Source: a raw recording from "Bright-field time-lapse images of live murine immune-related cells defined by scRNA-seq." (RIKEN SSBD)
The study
The depositors filmed single live mouse cells in bright field, then isolated each with an automated cell picker and assigned its type by single-cell RNA sequencing. One set covers three cell lines (T cell, leukemia, hematopoietic progenitor); the other covers primary peripheral blood mononuclear cells (CD4+ T, CD8+ T and B cells).

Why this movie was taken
It is one of many recordings pairing a cell's live images with its sequencing-defined type; it was not chosen for any event and may be uneventful. It shows one primary blood CD4+ T cell. No treatment, stimulus or control is recorded; medium, temperature and substrate are unknown. Imaging is greyscale transmitted light (Nikon Ti2-E inverted microscope, 20x objective), one focal plane, no reporter: brightness is optical contrast and depends on focus. There are 30 frames, 1 min apart, 0 to 29 min, in a single 32 x 32 µm panel. Original 100 x 100 px frames (0.32 µm per pixel) were enlarged 4x to 0.08 µm per pixel, which adds no detail, with one fixed contrast; no frames were dropped or averaged. The crop appears re-centred on the cell (inferred), so travel across the dish cannot be read.

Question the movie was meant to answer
What do the outline, size and bright-field texture of this cell look like over 29 min, and do they change?

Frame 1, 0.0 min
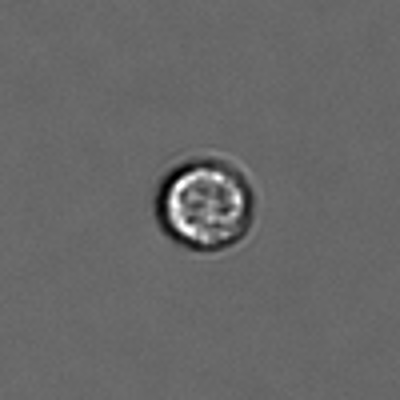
This CD4+ T cell is at rest in shape: a compact sphere with no leading edge or trailing uropod. It measures about 7 to 8 µm across its outer rim, within the range expected of a small, unactivated mouse lymphocyte, though size alone cannot tell naive from memory. In such cells the nucleus fills most of the volume, leaving a thin shell of cytoplasm with a few mitochondria. Beneath the membrane, a cortex of actin and myosin, tied to the membrane by ERM proteins, holds the cell round in the blood. Chemokine or antigen-receptor signals normally loosen that cortex, so the cell polarises and crawls, or spreads on a presenting cell.

No stimulus is recorded here, so the movie tests whether the cell keeps this form unprompted for 29 min. Its smooth, unbroken margin suggests an intact membrane and a cortex under tension, with only a slight flattening along one side. The mottled interior probably combines clumped chromatin with overlying organelles, but in bright field without a label, neither the nuclear edge nor any single granule can be identified. The bright inner ring is largely refraction by a rounded cell, so it should not be read as a nuclear envelope.

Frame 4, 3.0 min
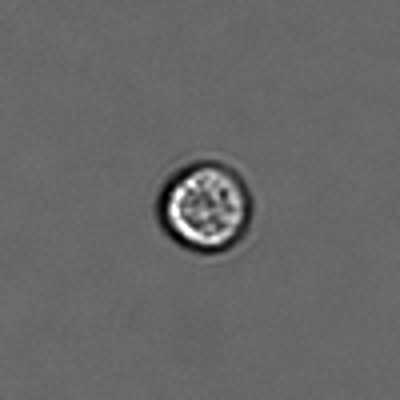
The CD4+ T cell stays round and unpolarised over these three minutes, holding its diameter at about 7 to 8 µm with no protrusion, bleb or uropod, so its cortex still appears to balance internal pressure. Its margin is not rigid, however: shallow flat facets and blunt corners come and go from minute to minute, and the slight flattening noted at the start is not a fixed feature. Small shifts in actomyosin tension could produce this, as could a weakly attached sphere rocking or turning.

The interior is far less constant than the outline. Its mottled pattern is rearranged in every frame, and no spot can be followed across a one-minute gap. Mitochondria and vesicles jostling in the thin cytoplasm probably contribute, but rotation of the whole cell would bring different organelles and chromatin into view just as quickly. The rim fades along one side at 1 min and recovers by 2 min, which fits a brief tilt or focus change better than membrane damage.

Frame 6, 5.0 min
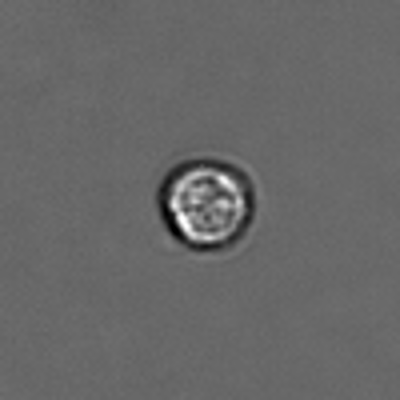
The CD4+ T cell is still resting in shape, with its diameter unchanged at about 7.5 µm and no organised front or rear, so nothing here suggests the start of crawling or spreading. At 3 min two flat facets meet at a blunt corner. By 4 min the cell has largely rounded up apart from a slight notch in the margin, and by 5 min one straight facet is back on the same side. Such quick recovery fits an elastic cortex whose local tension fluctuates, although a turning, slightly lopsided cell would look similar.

A very faint smudge lies just outside the new facet at 5 min. It could be a thin membrane fold or ruffle, but at this contrast it may equally be diffraction, and only persistence or growth would make it a protrusion. The interior changes again, to broader patches inside a more even bright ring, which could reflect a slightly different focal level as much as any movement of chromatin or organelles.

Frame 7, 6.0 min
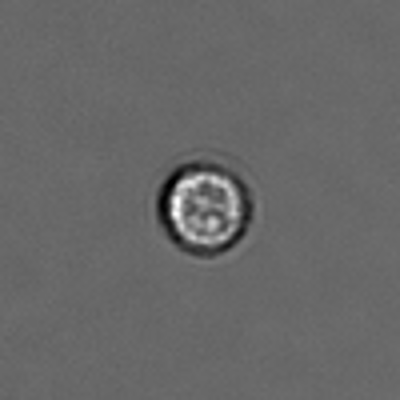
The CD4+ T cell rounds up again over this minute while keeping its diameter at about 7.5 µm, so it still shows no commitment to polarising or spreading. The straight facet seen at 5 min has largely relaxed into a curve, leaving a slight blunt corner on the opposite flank. The faint smudge beside that facet is gone, so it was not a lasting protrusion; a brief ruffle that retracted within a minute cannot be excluded, but diffraction remains the simpler reading.

Inside, a compact bright patch now lies off-centre, where the texture was more finely mottled before. It could be the bright patch seen near one flank at 5 min, carried round as the cell turned, or a different organelle or gap between chromatin clumps brought into focus. One-minute sampling cannot separate these. The fuller faint halo around the cell suggests a small focus change, which favours caution about the interior.

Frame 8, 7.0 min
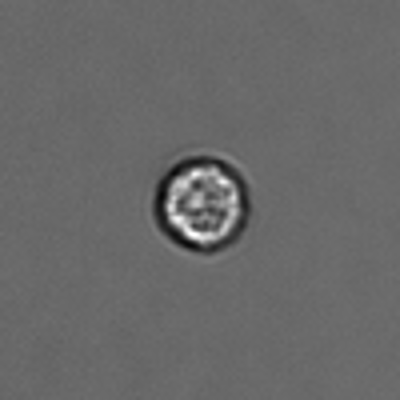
The CD4+ T cell's cortex stays closed and tense, keeping the outline near 7.5 µm, but the margin is again slightly angular: two shallow facets now meet at a blunt point. The point does not extend beyond the cell's general contour as a pseudopod would, and the opposite side stays rounded, so this is not yet a front or a uropod. Uneven actomyosin tension or a change in the lopsided cell's orientation would both explain it.

The compact bright patch of 6 min is gone from its place, and a broader one lies nearer the centre. The bright inner ring has also become scalloped where it was smooth. Organelles crowded between nucleus and membrane, or folds in the microvillus-bearing surface typical of resting lymphocytes, could break up the ring this way. Because the dark rim is also more even around the cell, a small turn or focus shift probably contributes, so actual organelle transport cannot be inferred.

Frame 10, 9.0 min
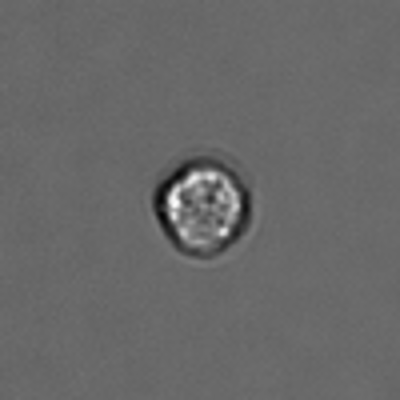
The CD4+ T cell first rounds up, then takes on its most angular outline so far, still without a distinct front or uropod. At 8 min the blunt point seen at 7 min has gone and the margin is almost circular. By 9 min straight facets meet at blunt shoulders on two opposite flanks, and the cell is roughly 8 µm across, slightly longer along one axis. That gain is only about one original pixel, so it does not show swelling or spreading. Uneven actomyosin contraction could flatten stretches of cortex and let the margin between them bulge. A tilted, lopsided cell could look the same, and the rim, paler at both ends of the long axis than at the shoulders, is compatible with tilt.

A faint arc has also appeared about 1 µm outside the margin, around one end of the long axis. It could be a thin membrane fold, but a fringe from an edge lying slightly out of focus is the simpler reading at this contrast. The interior becomes finer-grained, with a compact bright spot near the margin that could be a vesicle, though it has no clear counterpart at 8 min. Whether the shoulders and the arc persist will help separate early polarisation from the earlier reversible flickering.

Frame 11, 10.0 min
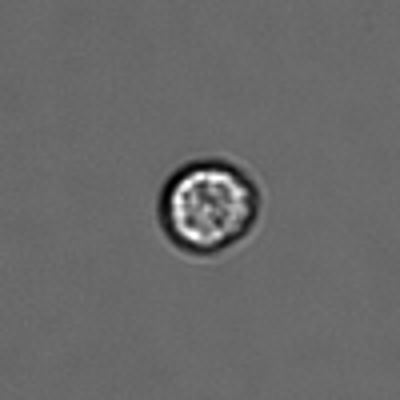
The CD4+ T cell relaxes most of the angular shape it had at 9 min, and the faint arc outside its margin has gone, so neither the paired shoulders nor the arc marked stable polarity. One flank is now smoothly round, while the opposite side forms a low, broad bulge bordered by a nearly straight facet. The longer axis has swung to point through this bulge, with the cell still about 8 µm across, so its mass seems to be redistributed or viewed from another angle rather than increased.

Beneath the bulge, the bright inner ring is interrupted by a greyer, patchy zone. This could be a pocket of cytoplasm beside an off-centre nucleus, where lymphocytes commonly gather their centrosome, Golgi and mitochondria. Locally weaker cortex could let such a pocket push outward, but rolling of a lopsided cell could equally bring it into profile. The darker, more even rim also suggests a focus change. The bulge would need to persist or extend to count as a developing front.

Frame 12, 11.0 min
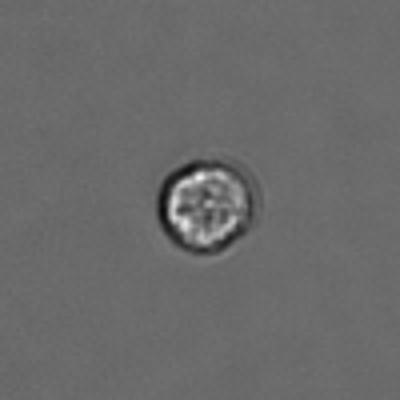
The CD4+ T cell loses the broad bulge of 10 min and returns to a nearly round body about 7.6 µm across, so that bulge did not grow into a stable thick front. Its margin on that side is now thin and pale, ending at a small blunt corner beside the remaining straight facet. The cortex may have drawn the bulge back in, or the lopsided cell may have rolled so that the bulge no longer lies in profile.

A faint arc now runs just outside this pale margin, about 0.8 µm beyond the rim and close to where the bulge's edge had been. It could be a thin, actin-supported sheet left as the thicker cytoplasm withdrew. However, an arc was already present on a neighbouring stretch of margin at 9 min, before the bulge formed, so withdrawal of the bulge cannot explain both. The uneven rim and dimmer inner ring also fit tilt or defocus, which can produce such a fringe. Persistence or outward growth would favour a lamella. The reshuffled interior does not settle the choice.

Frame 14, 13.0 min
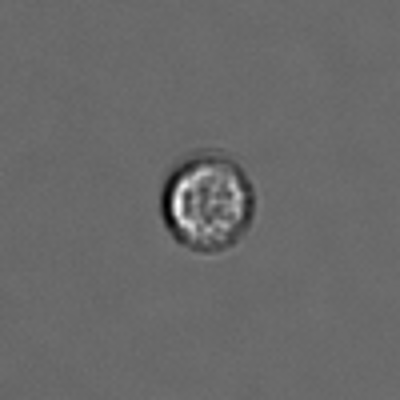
The CD4+ T cell has not built a lasting lamella: the faint arc seen at 11 min is gone by 12 min, when the margin there is full and dark again. At 13 min a similar arc, again less than 1 µm out, lies about a fifth of a turn round the cell. The interior shows that the cell itself hardly turned in plane: much of the central mottle, including a dark patch beside the bright inner crescent, keeps its place from 11 through 13 min, to within about 10 degrees. The arc therefore changed site without being carried round by a spinning cell. It could be a short-lived actin-supported fold, although resting T cells bear mainly microvilli, typically 0.3 to 0.4 µm long, while broad ruffles dominate monocytes and dendritic cells (PMC6167458). A fringe from tilt or focus also fits, because the rim is palest near the arc and on the side opposite it.

The body stays about 7.4 by 7.9 µm, but its slightly longer axis swings by roughly a right angle between 12 and 13 min, so nothing indicates growth or sustained polarity. With the interior nearly still, that swing probably reflects local cortical reshaping or a modest tilt. Organelles and chromatin can thus hold their arrangement for about two minutes here, so the faster scrambling at earlier times probably owes much to rolling or focus. Only beneath the paler rim does the texture become clearly finer.

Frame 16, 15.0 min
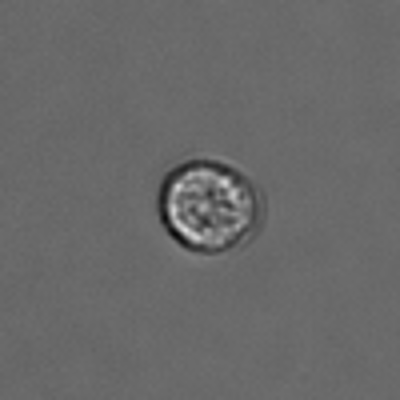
The CD4+ T cell keeps reshaping its margin without polarising. At 14 min the arc of 13 min is gone and the rim is dark and full, but slightly angular, with a shallow notch on one flank. By 15 min the notch has smoothed out, and a faint arc lies about 0.9 µm outside a thinned, pale margin roughly a quarter-turn from the 13 min site. The body remains 7.5 to 8 µm across.

Arcs at 9, 11, 13 and 15 min, each of the first three absent a minute later, could be actin-supported folds that collapse and re-form elsewhere, perhaps as the cell probes its surroundings. A wobbling cell casting a fringe remains possible, especially with the rim fading beside this arc.

A bright spot near the margin and another near the centre lie in similar places at 14 and 15 min, but the surrounding mottle matches little better than in unrelated frames. The steadiness seen from 11 to 13 min has therefore ended, and two spots alone cannot show whether the cell turned, tilted or moved out of focus.

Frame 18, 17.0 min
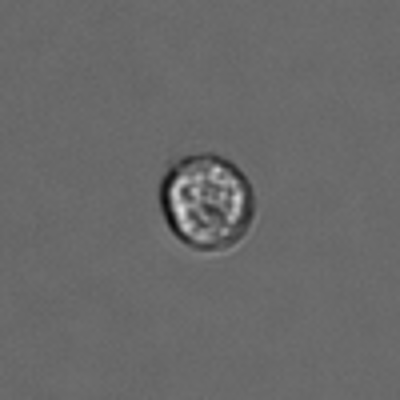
The CD4+ T cell's surface stays restless without committing to a front. At 16 min a faint arc, again less than 1 µm out, lies about a sixth of a turn round the margin from its 15 min site, and by 17 min it has gone. A fold could have travelled sideways as actin assembled at one end and disassembled at the other, or one could have collapsed while another rose nearby. Between 15 and 16 min the darkest rim and bright inner crescent shift round the cell in the opposite sense to the arc, so simple in-plane spinning cannot explain both, although changing tilt still could.

By 17 min the cell has a closed rim, dark on one side and paler along another flank, and is slightly oval, about 7.4 by 8 µm, within its earlier range. Greyer gaps about 1.2 µm wide now interrupt the inner ring at two nearly opposite places. They may be thicker cytoplasm between nucleus and cortex, but the coarser interior also suggests a changed focal level.

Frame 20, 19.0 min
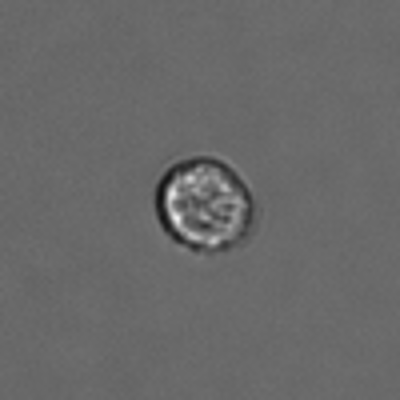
The CD4+ T cell rounds up and then becomes angular again, still without forming a front or uropod. At 18 min its margin is almost circular, and the bright inner ring has closed over both grey gaps seen at 17 min. Those gaps were therefore not stable pockets of cytoplasm in profile, and a turn or focus change explains them more simply. By 19 min a straight facet ends at a blunt corner, and the cell is drawn out to about 8.2 by 7.3 µm, clearly less round than a minute earlier although its projected area is about the same.

The long axis ends just round from that corner, where the rim becomes thin and finely broken with only a very faint shadow outside it, so its exact length is uncertain. Small actin-supported folds or clustered microvilli could roughen the surface this way, but they are near or below the resolution limit, and tilt would also thin the rim there. The opposite rim stays dark and continuous, so nothing suggests general membrane damage. The interior reorganises in both minutes, so no organelle can be followed.

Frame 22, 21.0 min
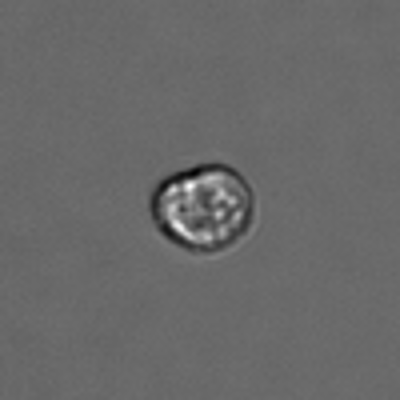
The CD4+ T cell redistributes its shape more than at any earlier point, but it has not committed to a front or uropod. At 20 min the body is nearly round, with a broad grey crescent, up to about 1.4 µm wide, between the bright inner ring and the margin, on the side where the rim was thin and broken at 19 min. A small dark knob juts from the margin at one end of it, perhaps a membrane fold. The crescent could be a thin skirt of cytoplasm pushed out by actin, although tilt and focus could widen the rim in the same way.

By 21 min crescent and knob have gone. The cell is oval, about 8.4 by 7.0 µm, with a blunt lobe on the side roughly opposite and a shallow dent in the flank beside it. Its projected area is little changed, so this is not growth. Actomyosin may be tightening at the dent and pressing cytoplasm into the lobe; a lopsided cell rolling into profile remains possible. Since earlier bulges faded within a minute, only persistence would indicate polarity.

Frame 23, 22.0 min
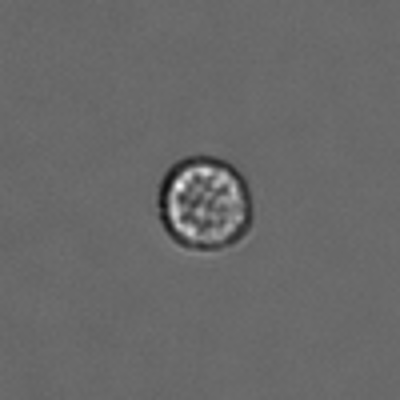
The CD4+ T cell gives up its lobed shape within a minute and returns to a nearly round body, about 7.4 by 7.6 µm, so the lobe of 21 min was not the start of stable polarity. The dent beside it has also smoothed out. If actomyosin had tightened there, its pull has probably evened out, letting cortical tension and internal pressure restore the rounder form. A lopsided cell rolling until its lobe lay out of profile would look the same. Projected area is little changed, so there is no clear sign of lost volume.

The rim is now thick and dark almost all round, apart from a tiny nick near the former lobe, which could be a leftover membrane fold but is close to pixel size. On the opposite flank, a blunt corner has a broader, greyer rim, no larger than earlier transient ones. The interior has changed from coarse patches to a fine mottle inside a fuller bright ring, so focus or orientation probably shifted too.

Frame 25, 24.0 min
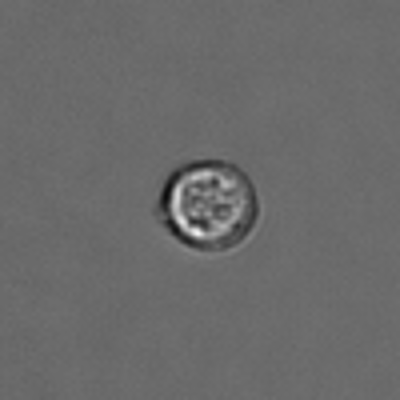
The CD4+ T cell becomes more lopsided over these two minutes, and for once the asymmetry builds on the same side rather than vanishing within a minute. The greyer rim beside the blunt corner at 22 min is broader along that flank at 23 min, and by 24 min it is a crescent about 1 to 1.5 µm wide, on the same flank that carried the crescent at 20 min. Cytoplasm may be collecting there as actin pushes out a thin skirt and the nucleus sits off-centre, an arrangement that can precede polarisation. The body stays about 7.4 by 7.8 µm, so this is not spreading or growth.

Nearly opposite, a faint tuft less than 1 µm long now breaks the dark rim, close to the nick seen at 22 min. It could be a membrane fold or microvillus cluster, but it is not visible there at 23 min and is too small to call a uropod. Progressive tilt would also widen one rim and darken the other. The rim has in fact been darkest on the side away from this flank in almost every frame so far, so a steady lean or slanted illumination could favour crescents here, and commitment to a front remains unproven.

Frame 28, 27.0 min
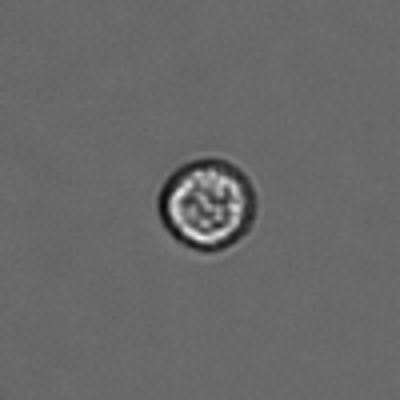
The CD4+ T cell lets its longest-lasting asymmetry fade without polarising. The grey crescent reaches its widest, about 1.7 µm, on the same flank at 25 min, now with dark speckles where the bright inner ring is interrupted. It is narrower at 26 min and replaced by an even dark rim by 27 min. Organelles in a cytoplasmic pocket beside an off-centre nucleus could give the speckles, and the cortex may then have drawn that pocket back in. The tuft of 24 min is gone by 25 min, when a faint arc lies outside the margin nearly opposite the crescent; that arc has gone by 26 min. Neither matured into a uropod or front.

Between 26 and 27 min the interior does something it has rarely allowed us to see: the mottle of 26 min reappears turned by about 50 degrees in plane. Either the whole cell turned or the nucleus and its surroundings turned inside it. The darkest side of the rim does not make the same turn, so that shading is probably not a fixed structure carried by the cell, and lighting or lean must contribute to it. Real rotation therefore helps scramble the texture, and a turn combined with tilt could also have taken the crescent out of view. At 27 min the body is about 7.7 by 7.5 µm, with shallow facets, so the asymmetry left no clear change in size.

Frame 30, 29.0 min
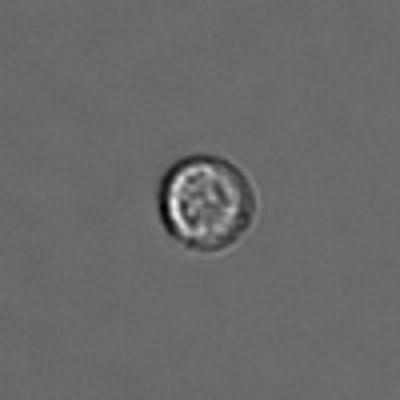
The CD4+ T cell ends the recording lopsided again, but without a leading edge or uropod. At 28 min it is nearly round, 7.5 to 8 µm across, with slightly blunt corners. By 29 min the bright inner ring sits off-centre, leaving a grey crescent up to about 1.5 µm wide, overlapping the flank that carried one at 20 and 23 to 26 min. This could be cytoplasm gathered beside an eccentric nucleus. A small ring-like speck within it may be a vesicle or other organelle, although a surface fold would look similar. A dark dot also indents the margin near one end of the crescent. Because the rim has been darker on the opposite side throughout, a standing lean or slanted illumination could favour crescents here, and with no later frame, persistence cannot be tested.

Over 29 min, the cell stays near 7 to 8 µm and intact, with its projected area about the same at the end as at the start and no sustained polarity or spreading. Its margin repeatedly deforms and recovers, probably reflecting a tense, adjustable actomyosin cortex combined with rocking. The texture held still only from 11 to 13 min and turned as a unit from 26 to 27 min; otherwise organelle movement cannot be separated from orientation or focus.

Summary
This primary CD4+ T cell behaves like a resting lymphocyte: it holds a compact, near-spherical form while its surface keeps deforming and recovering. In resting leukocytes, active ERM proteins tie the membrane to its actin cortex and help maintain tension and symmetry until chemoattractants break it (PMC7073024). That cortex probably springs the margin back here, although rocking of a lopsided cell could mimic many of the changes.

The cell begins round at 0 min, and shallow facets come and go through 7 min. It turns angular at 9 min, bulges broadly at 10 min and is nearly round again at 11 min. Faint arcs appear just outside the margin at 9, 11, 13, 15, 16 and 25 min, never at a lasting site. The cell is drawn out at 19 min, and the strongest deformation, an oval with a blunt lobe and a dent at 21 min, is gone by 22 min. A grey crescent seen at 20 min returns to the same flank at 22 to 23 min, is widest at 25 min and fades by 27 min; another, overlapping that flank, is present at 29 min. No stable front, uropod, spreading, division or death is seen. The same imaging does reveal fronts: a CD8+ T cell from this set repeatedly elongates and rounds up.

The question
The movie answers partly. Outline and size are clear: the cell is round to slightly angular and mostly 7 to 8 µm across, reaching about 8.4 by 7.0 µm at 21 min. The outline changes repeatedly but reversibly (compare 0, 9, 10, 21 and 22 min), with no net growth: projected area is about 46 µm² at both 0 and 29 min. One-pixel differences in diameter are not meaningful.

The texture is a mottled interior inside a bright, largely refractive ring. It changes beyond recognition in most one-minute steps, with two informative exceptions: it stays nearly in place from 11 to 13 min, and from 26 to 27 min it reappears turned by about 50 degrees. Rotation is therefore one real cause. The rest is not answered: one focal plane, no label and one-minute sampling cannot separate organelle or chromatin movement from rolling, tilt or focus, and contrast also weakens in the middle of the recording. One cell cannot define a CD4+ T-cell appearance; a B cell from this set is just as round and its texture just as changeable.

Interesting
1. Faint arcs about 1 µm or less outside the margin recur at changing sites (9, 11, 13, 15, 16 and 25 min). Between 11 and 13 min the arc shifts by about a fifth of a turn while the interior stays put, so in-plane spinning does not carry it. They could be short-lived actin-supported folds. Confidence is low, because tilt or focus could cast similar fringes and resting T cells bear mainly microvilli rather than ruffles (PMC6167458). Imaging F-actin and membrane every few seconds in several planes, with and without Arp2/3 inhibition, would test this.

2. A grey crescent recurs on one flank (20, 23 to 26 and 29 min). It could be cytoplasm gathering beside an eccentric nucleus, an abortive step toward polarity. Confidence is low, because the rim is darker on the opposite side in every frame and that shading does not follow the turning interior at 26 to 27 min, so slanted light or a steady lean may favour it. Labelling nucleus, centrosome and membrane in three dimensions, then adding chemokine, would show whether it predicts a front or uropod.

3. The lobe and dent at 21 min vanish within a minute. This suggests a brief imbalance in cortical tension; confidence is moderate for the shape change and low for its cause. Myosin imaging, blebbistatin treatment and a rotation marker could separate contraction from rolling.

